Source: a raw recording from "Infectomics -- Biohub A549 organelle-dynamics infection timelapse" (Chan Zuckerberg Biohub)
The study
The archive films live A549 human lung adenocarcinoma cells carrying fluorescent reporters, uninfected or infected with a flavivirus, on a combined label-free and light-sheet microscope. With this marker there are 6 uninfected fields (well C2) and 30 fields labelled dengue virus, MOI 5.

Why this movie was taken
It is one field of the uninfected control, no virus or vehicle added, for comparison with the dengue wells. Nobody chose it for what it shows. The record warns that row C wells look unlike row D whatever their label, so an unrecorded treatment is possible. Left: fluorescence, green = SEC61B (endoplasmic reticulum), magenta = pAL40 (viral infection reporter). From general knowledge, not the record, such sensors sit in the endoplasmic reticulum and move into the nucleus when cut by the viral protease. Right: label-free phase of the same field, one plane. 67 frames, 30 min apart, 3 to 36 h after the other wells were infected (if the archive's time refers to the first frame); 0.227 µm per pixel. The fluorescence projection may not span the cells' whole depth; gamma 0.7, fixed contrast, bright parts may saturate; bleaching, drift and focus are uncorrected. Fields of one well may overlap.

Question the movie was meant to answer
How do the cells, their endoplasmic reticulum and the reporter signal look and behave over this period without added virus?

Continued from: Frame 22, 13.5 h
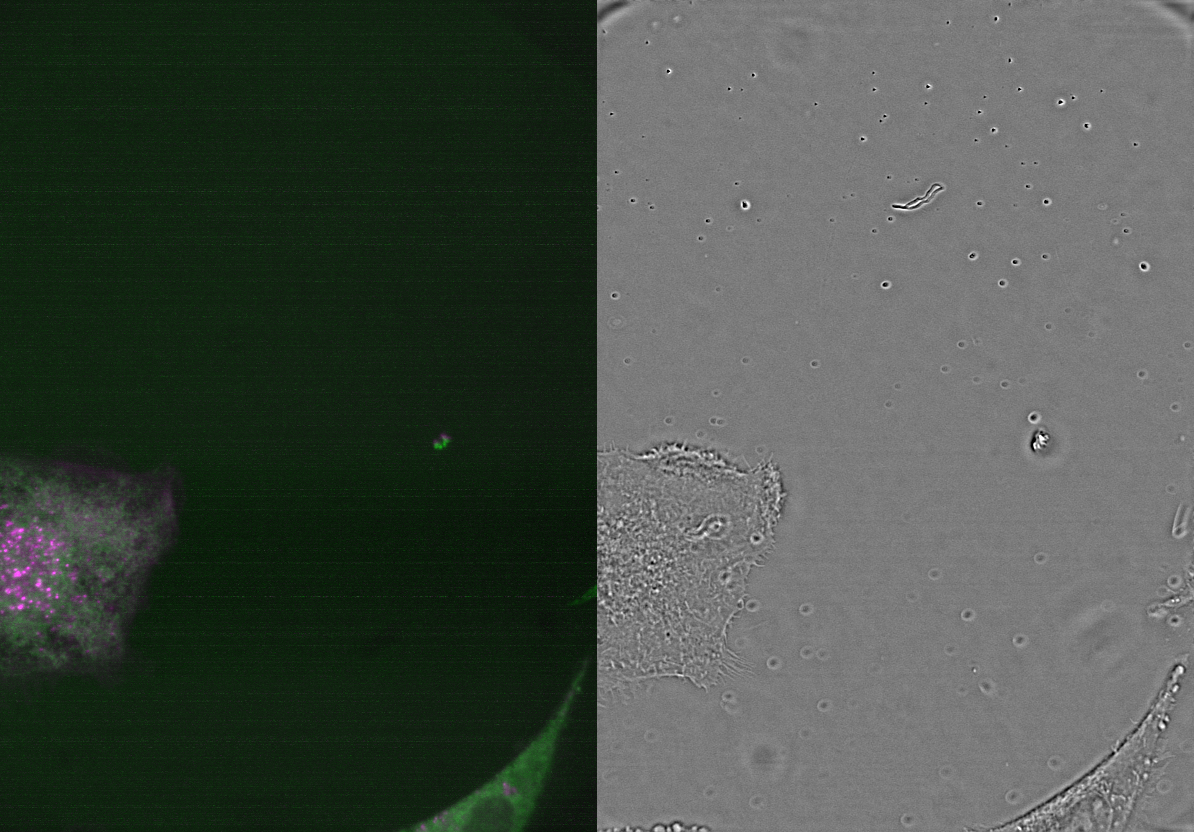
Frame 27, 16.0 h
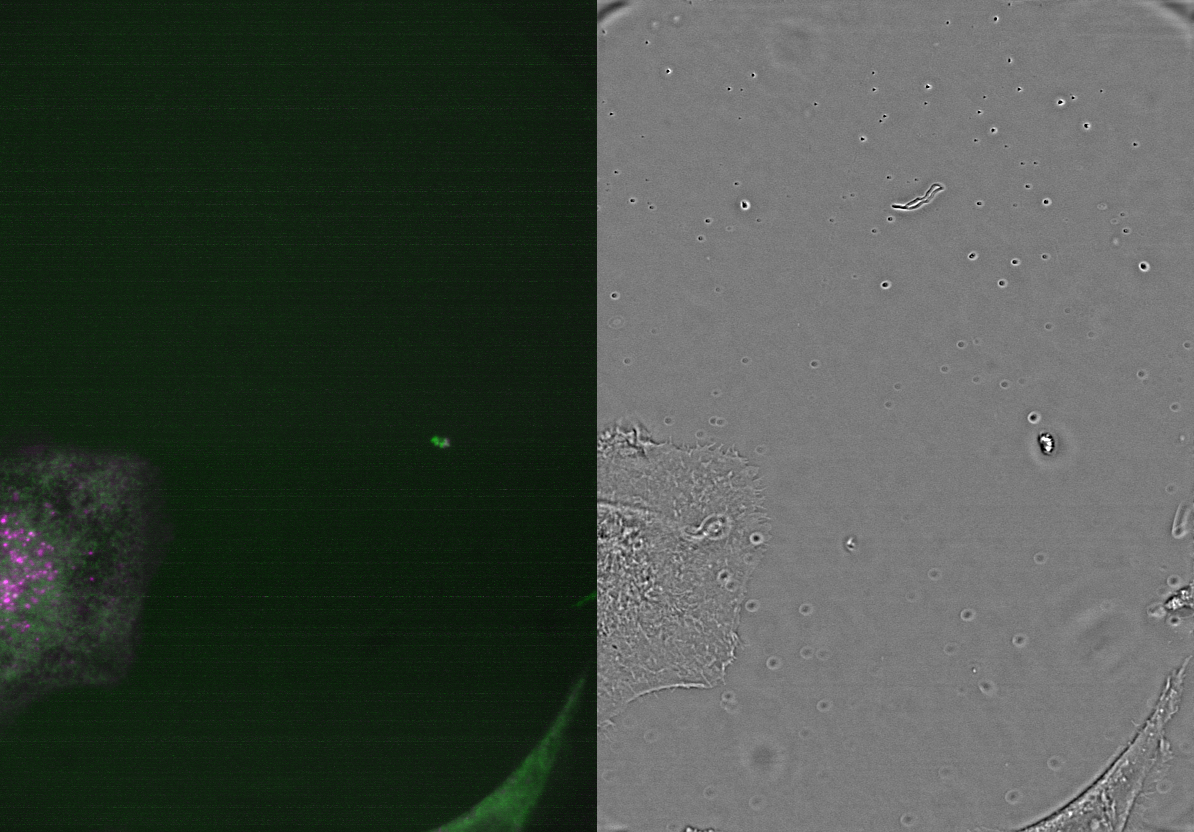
The left cell stops advancing and settles into a broad, flat lamella. Its front straightens as the upper corner gives back several micrometres and the lower corner gains about 3 µm, while the lower margin becomes a smooth concave arc, probably under contractile tension between adhesions. Ruffles keep flaring on the upper edge, largest at 14.5 h, gone by 15.0 h and smaller again at 16.0 h, but without lasting net advance. The steering I inferred at 13.5 h therefore did not carry the cell further.

From 14.5 h a sharp line bounds its granular body, probably the step from thick body to thin lamella, though a fold or overlapping cell is possible. SEC61B is patchier and weaker in the lamella, fitting thinner cytoplasm, but bleaching could contribute. pAL40 puncta scatter outward at 14.0 h, then lie deeper by 16.0 h, arguing for redistribution rather than accumulation.

The lower-right cell keeps its SEC61B-rimmed nucleus in view through 15.5 h and part of it at 16.0 h, while its ER-filled arm stays extended and its beads become sparse. pAL40 haze inside the nucleus stays about level with the cytoplasm in every frame, so its reporter remains unenriched there.

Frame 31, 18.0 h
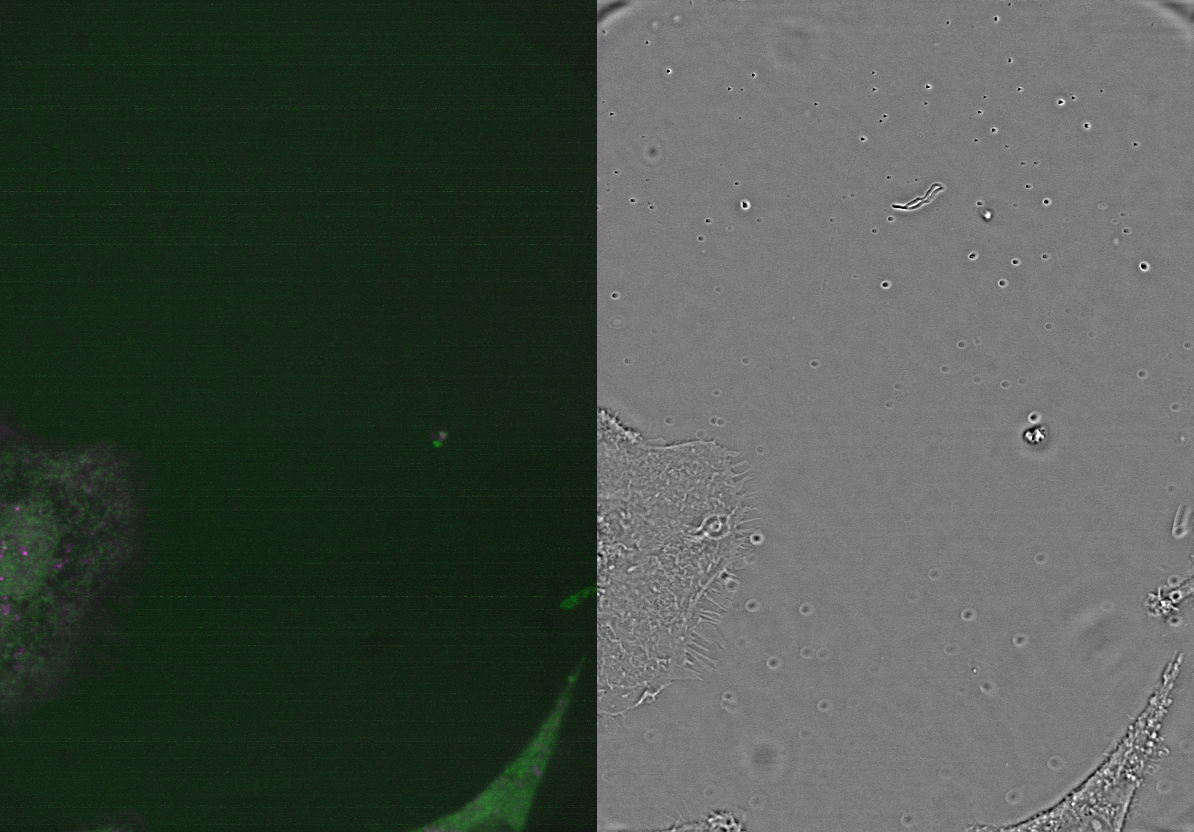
The left cell is retracting the lower half of its lamella while its upper half holds. Ruffles rise on both flanks at 16.5 h and subside by 17.0 h without lasting gain. The lower front then pulls back up to about 9 µm, mostly from 17.0 to 18.0 h, leaving parallel retraction fibres. By 18.0 h ruffling resumes on the upper side, nearer the body, consistent with protrusion shifting away from the retracting flank.

Its pAL40 puncta thin from a dense cluster to a few. Movement out of view or out of the imaged depth, bleaching and degradation could all contribute. SEC61B is now strongest in a rounded central zone, perhaps ER around or over the nucleus; pAL40 does not visibly fill it, but the nuclear outline is uncertain. The whole image also brightens slightly at 18.0 h, which flattens contrast.

The lower-right arm becomes more granular, as if vesicles or other organelles had moved in, while its tip draws back slightly. Its neighbour's ER-filled process extends, recedes and returns. At the bottom of the field another cell edge, first glimpsed as a row of bright beads at 15.0 h, pushes further in from 17.0 h with a beaded, ruffled margin.

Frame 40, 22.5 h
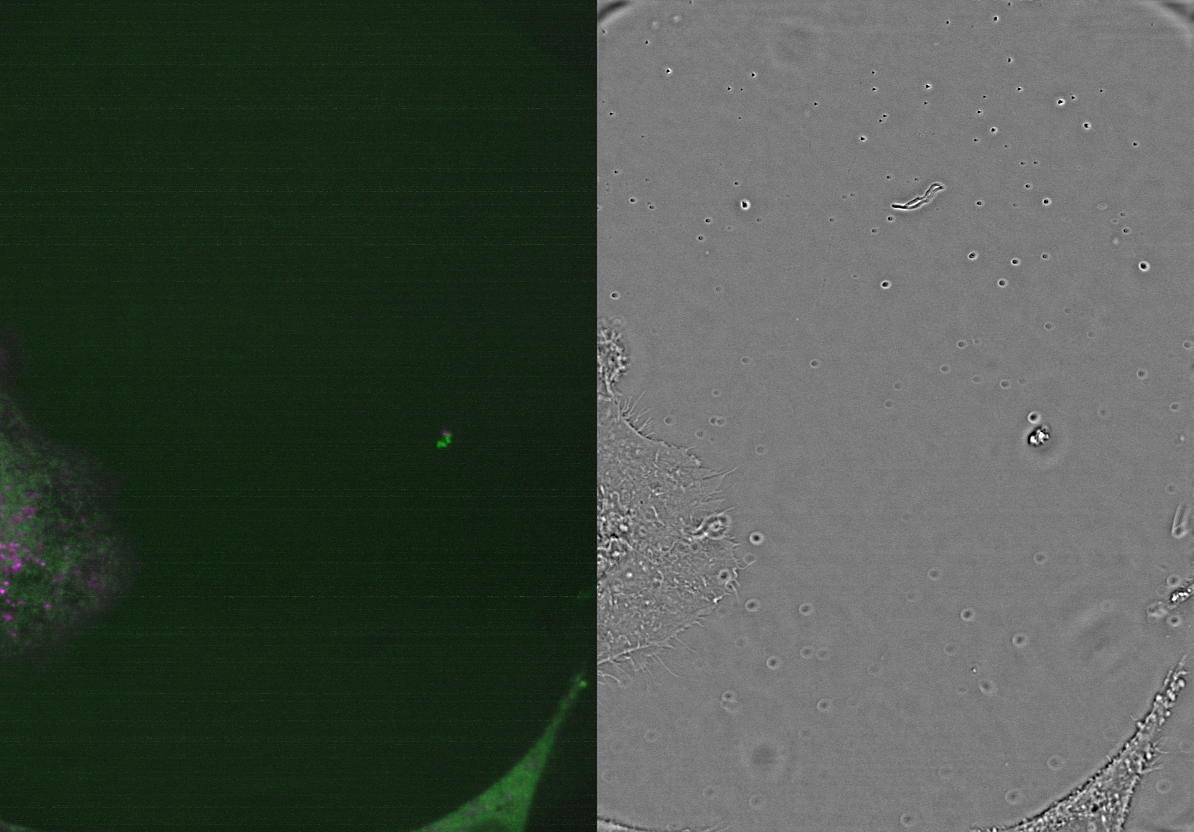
The left cell collapses its front and rebuilds it within about an hour. By 19.5 h most of the margin has pulled back roughly 10 µm from where it stood at 18.5 h, with ER drawn back too, leaving a comb of long retraction fibres along nearly the whole front. From 20.0 h the cell spreads over those same fibres, and by 20.5 h it has regained its reach, so a visible cell body retracts and re-extends along its own tracks without dividing. By 22.5 h it is a narrower, blunt wedge: the upper corner has been lost and the lower margin has drawn in about 10 µm at the edge of view, so contraction at both flanks probably leaves a central protrusion.

The SEC61B-rich central zone leaves view by 19.5 h and pAL40 puncta nearly disappear; ER-rich cytoplasm returns from 20.0 h and puncta form a dense cluster by 22.0-22.5 h. This fits movement in and out of view for that dip. The rounded SEC61B zone is no longer distinct, so nuclear reporter is not assessable in this cell. A granular lobe with pAL40-channel haze, a ruffle or another cell's edge, appears above at 22.5 h.

The lower-right arm stays anchored and ER-filled, its tip again beaded, whereas its neighbour's process largely withdraws. The ruffling edge at the bottom settles into a smooth margin, then leaves view.

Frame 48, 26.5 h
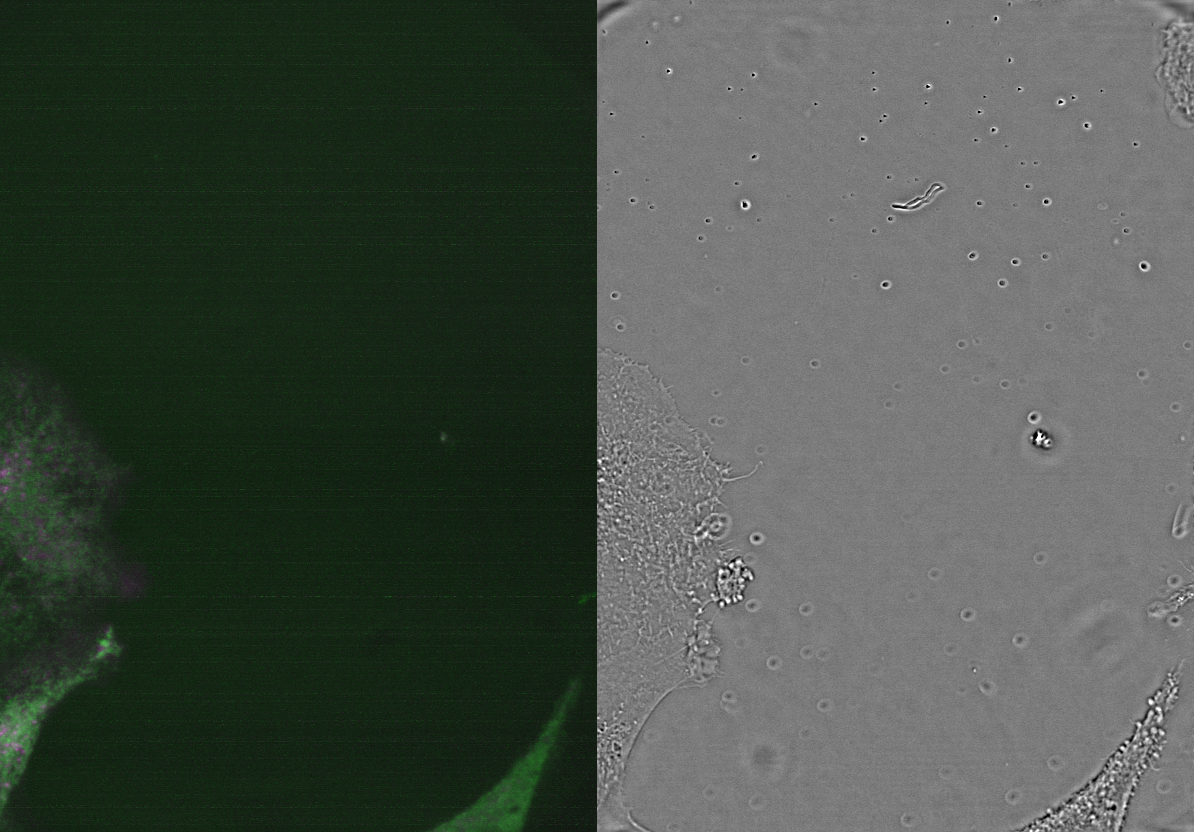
The left cell loses and then widens its lower front, and a second cell with much brighter SEC61B joins it from below. The granular lobe seen above it at 22.5 h was probably this cell's own ruffle: by 23.0 h a concave margin links the two, and by 24.0 h lamella fills that gap. Between 24.0 and 24.5 h the lower front pulls back roughly 12 µm, leaving a comb of retraction fibres; ruffles then spread over it, and a thick one with pAL40-channel haze but little SEC61B stands at the front by 26.5 h.

Between 24.5 and 25.0 h the second cell's process reaches just over 20 µm into view along the first cell's lower side, gaining several more by 25.5 h. It thickens by 26.0 h, and a smooth arc bounds it below, probably under tension. Its bright SEC61B tip spots, perhaps compacted ER, shrink by 26.5 h. The sharp SEC61B difference supports two cells in contact or overlapping.

pAL40 puncta fade by about 25.0 h and partly return, favouring movement in and out of the imaged region for this dip. No nuclear reporter is recognisable. The lower-right arm stays anchored; a ruffled edge with little SEC61B enters above it, far up the field, at 26.5 h.

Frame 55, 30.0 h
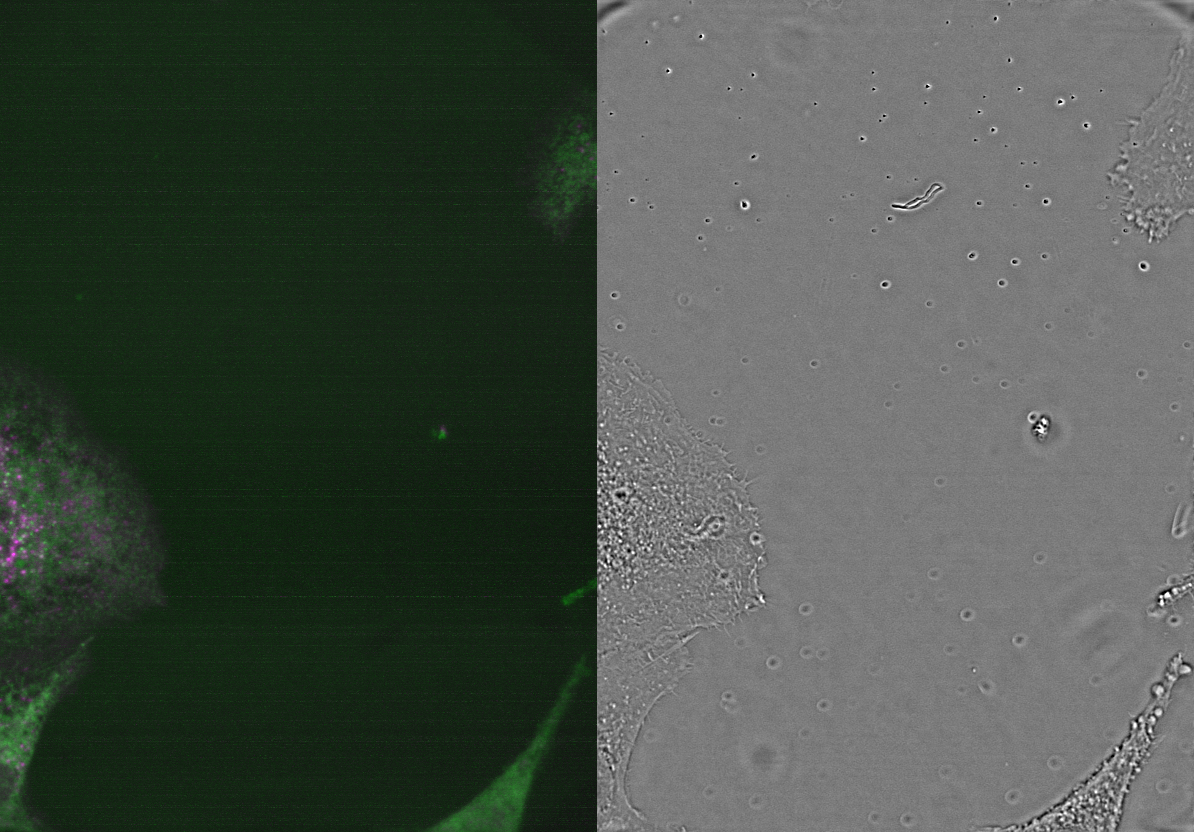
The left cell turns its ruffling margin into a smooth, flat front, gaining roughly 7-10 µm mostly by 27.5 h and then holding. The thick ruffle flattens by 27.0 h; another at the front's lower corner at 28.0 h is gone by 29.0 h without adding reach, so the first push probably formed adhesions that later ruffles did not extend. SEC61B-labelled ER follows but stays faint near the rim.

Granular cytoplasm moves in behind, and pAL40 puncta form a dense cluster by 30.0 h, again consistent with organelles entering view. Some spots also appear in the SEC61B channel, favouring autofluorescent lysosomes as one source, though overlap is possible.

The brighter cell below loses its compact tip spots by 28.0 h and draws its process back several micrometres, keeping its concave margin and a visible boundary. By 29.5-30.0 h a SEC61B-poor oval, probably its nucleus, enters at the edge of view; SEC61B there is about half that of the cytoplasm and pAL40 slightly lower, so no nuclear reporter is recognisable. The upper-right cell recedes, then spreads a ruffle-fringed lamella by 30.0 h, now with clear ER. The lower-right arm stays anchored with beads along it, while its neighbour's process re-extends.

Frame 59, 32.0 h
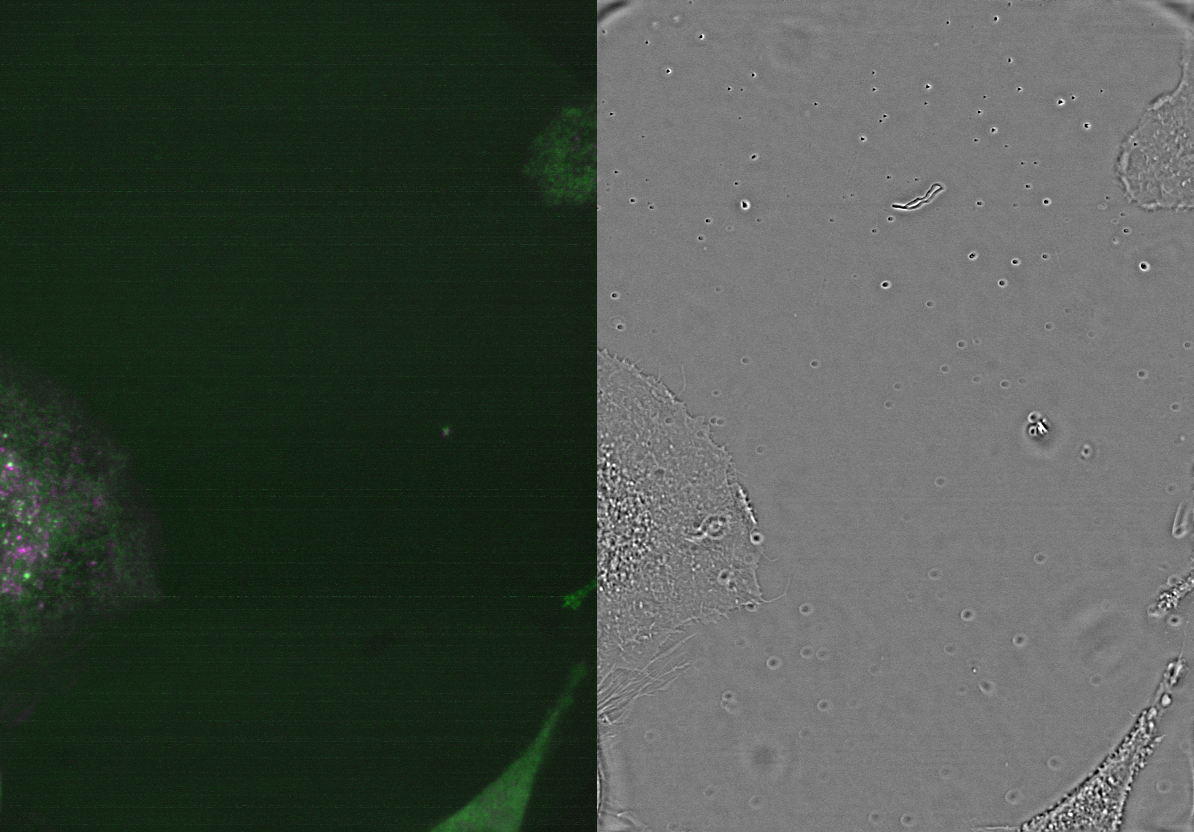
The brighter cell below the left cell has probably rounded up to divide. Its process, with part of a probable nucleus, held through 31.5 h, then almost all of it left view by 32.0 h, at least 15-18 µm within half an hour. It leaves a comb of oblique retraction fibres along its former track, and at the edge of view a tall, smooth, high-contrast arc replaces its flat margin, as a thick rounded cell would produce. The same change accompanies mitotic rounding in another uninfected field of this well. Simple detachment under contractile tension would also leave fibres, and no chromosomes or cleavage are in view, so division is not proven. SEC61B left with it, confirming a separate cell. Before it went, pAL40 in the probable nucleus was lower than in the cytoplasm, so there was no sign of nuclear reporter. Faint pAL40-channel haze remains near the fibres, perhaps a thin remnant of its own edge or of the left cell's lamella.

The left cell keeps its reach despite losing this neighbour, so its front does not depend on that contact for anchorage. Only a narrow ruffle rises there by 32.0 h. Its central puncta stay clustered, and SEC61B-channel spots are clearer, some lacking pAL40 signal. Mixed lysosomes, some perhaps holding ER material, are possible.

The upper-right cell swaps its spiky lower edge for a smoother, ruffled rim, withdrawing about 6 µm there. The lower-right arm stays anchored.

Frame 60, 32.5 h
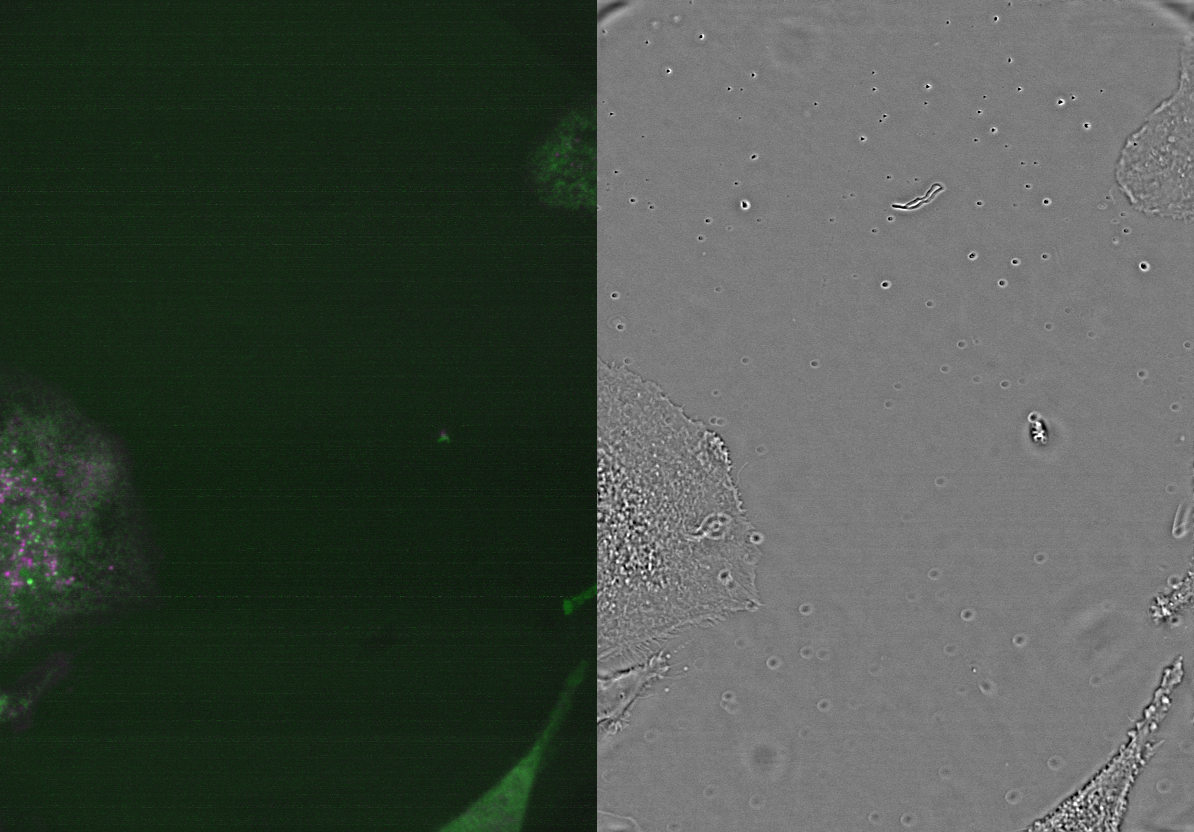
The brighter cell below the left cell, or a daughter of it, is probably already respreading along the track given up at 32.0 h. A ruffle-edged process about 13 µm long now lies where mainly retraction fibres remained, and the tall arc of the presumed rounded body has gone from the edge of view. Return this soon after rounding fits leaving mitosis, as I suggested for the lower-right cell at 8.5 h; retraction fibres are known to guide daughters back into the mother's footprint [PMC7614879]. SEC61B is bright only near the base, while the outer fold carries mainly pAL40-channel haze, consistent with membrane and cytoplasm advancing before ER. A different neighbour, or recovery without division, remains possible because the body is out of view.

The left cell holds its forward reach while its upper margin draws in a few micrometres and a compact ruffle thickens at the upper front, with haze behind it. Its granules and pAL40 puncta spread slightly forward, fitting organelle movement rather than new reporter. No nuclear signal is recognisable. The lower-right arm stays anchored.

